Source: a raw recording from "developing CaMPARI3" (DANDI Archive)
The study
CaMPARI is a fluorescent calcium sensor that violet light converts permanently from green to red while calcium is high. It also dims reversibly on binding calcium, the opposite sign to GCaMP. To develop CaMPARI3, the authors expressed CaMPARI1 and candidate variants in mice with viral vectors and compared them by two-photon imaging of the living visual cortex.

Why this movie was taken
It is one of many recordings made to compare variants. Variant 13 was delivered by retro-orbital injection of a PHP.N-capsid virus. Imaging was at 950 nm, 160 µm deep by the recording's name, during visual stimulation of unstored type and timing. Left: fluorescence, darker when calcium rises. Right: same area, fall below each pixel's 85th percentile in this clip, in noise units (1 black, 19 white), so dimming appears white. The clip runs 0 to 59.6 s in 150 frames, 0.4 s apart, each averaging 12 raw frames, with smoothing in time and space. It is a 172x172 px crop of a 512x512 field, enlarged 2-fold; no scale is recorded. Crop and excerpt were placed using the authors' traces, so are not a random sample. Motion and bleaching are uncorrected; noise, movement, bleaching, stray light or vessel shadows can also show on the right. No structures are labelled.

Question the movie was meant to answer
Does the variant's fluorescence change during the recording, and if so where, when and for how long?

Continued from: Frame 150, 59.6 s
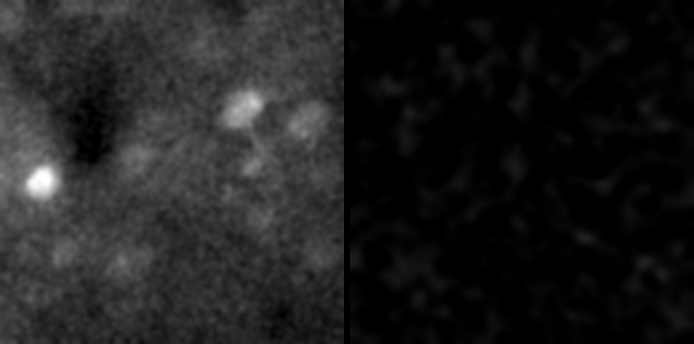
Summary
Neurons in superficial mouse visual cortex carry variant 13, which dims reversibly when calcium binds. Firing is known to admit calcium through voltage-gated channels, and pumps and exchangers then remove it. One neuron, the brighter of a pair, dimmed clearly four times: about 2–9.6 s (deepest 4.4–4.8 s), 12–17.6 s, 36–42 s and 44–50.4 s, and more weakly at 52–58 s. Its soma lost 13–30% of its fluorescence, and each time it came back to a bright level, which bleaching or permanent conversion would not allow. A thin process below it, probably its dendrite, faded with the stronger dips. The neuropil dimmed too, by up to 9%, near 4, 12, 28, 36, 44 and 52 s and only weakly near 20–22 s. The brightest cell lost much less, and the cells stayed in place, so general light loss or sideways movement does not explain it. Calcium in many axons and dendrites, driven about every 8 s, is the likeliest cause. A small focus or blood-volume effect remains possible. A faint soma below the vessel gap probably responded weakly in several cycles. The paired neighbour and the brightest cell gave no clear response.

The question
Largely answered. Variant 13's fluorescence does change, reversibly: strongly in one soma, in five dips of about 5–7 s, weakly in a probable second soma, and diffusely in the neuropil. The best evidence is 37.2–39.2 s and 45.6–46.8 s, when the active soma stays dimmed while neuropil dimming lifts; 42.4 s shows recovery. Onsets lie on a spacing of about 8 s. Another recording from this mouse, and one of variant 18 in a second mouse, also show neuropil dimming about every 8 s, although one of variant 14 does not. Related CaMPARI work used 4 s gratings in 8 directions with 4 or 8 s of grey (PMC9871923), so a visual drive is probable. It is not proved, because stimulus times were not stored. The movie cannot show how many spikes each dip represents or how variant 13 compares with others. The area was chosen using the authors' traces, so one strongly active cell is not a response rate.

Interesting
1. The active neuron answers some cycles strongly (near 4, 12, 36 and 44 s), one more weakly (52 s), and others hardly at all (20 and 28 s). Direction or orientation preference would do this, though changing brain state could too. The selectivity is fairly certain, its cause unknown. Aligning the dips with the stimulus log over repeated directions would decide.

2. The dip's shape varies: the first builds over 2–3 s, the third in about 1–1.5 s, the fourth holds a plateau of about 3 s, and the fifth has two steps. Purified CaMPARI1 releases calcium over about 3 s (PMC6202339), but the fourth dip returns in about 2 s, so its plateau probably needs continued calcium entry. Confidence is moderate for the shapes, low for the spike patterns. Evoking known spike numbers while imaging faster, without smoothing, would test it.

3. The neuropil dips are brief and shared, and a faint soma below the vessel gap joins in, sometimes later than the active cell. Coherent neuropil responses to gratings are known in this cortex (PMC5519560). Confidence is moderate for neuropil calcium and for that soma. A calcium-insensitive marker, imaged in several planes with vessel diameter tracked, would separate calcium from focus and blood volume.

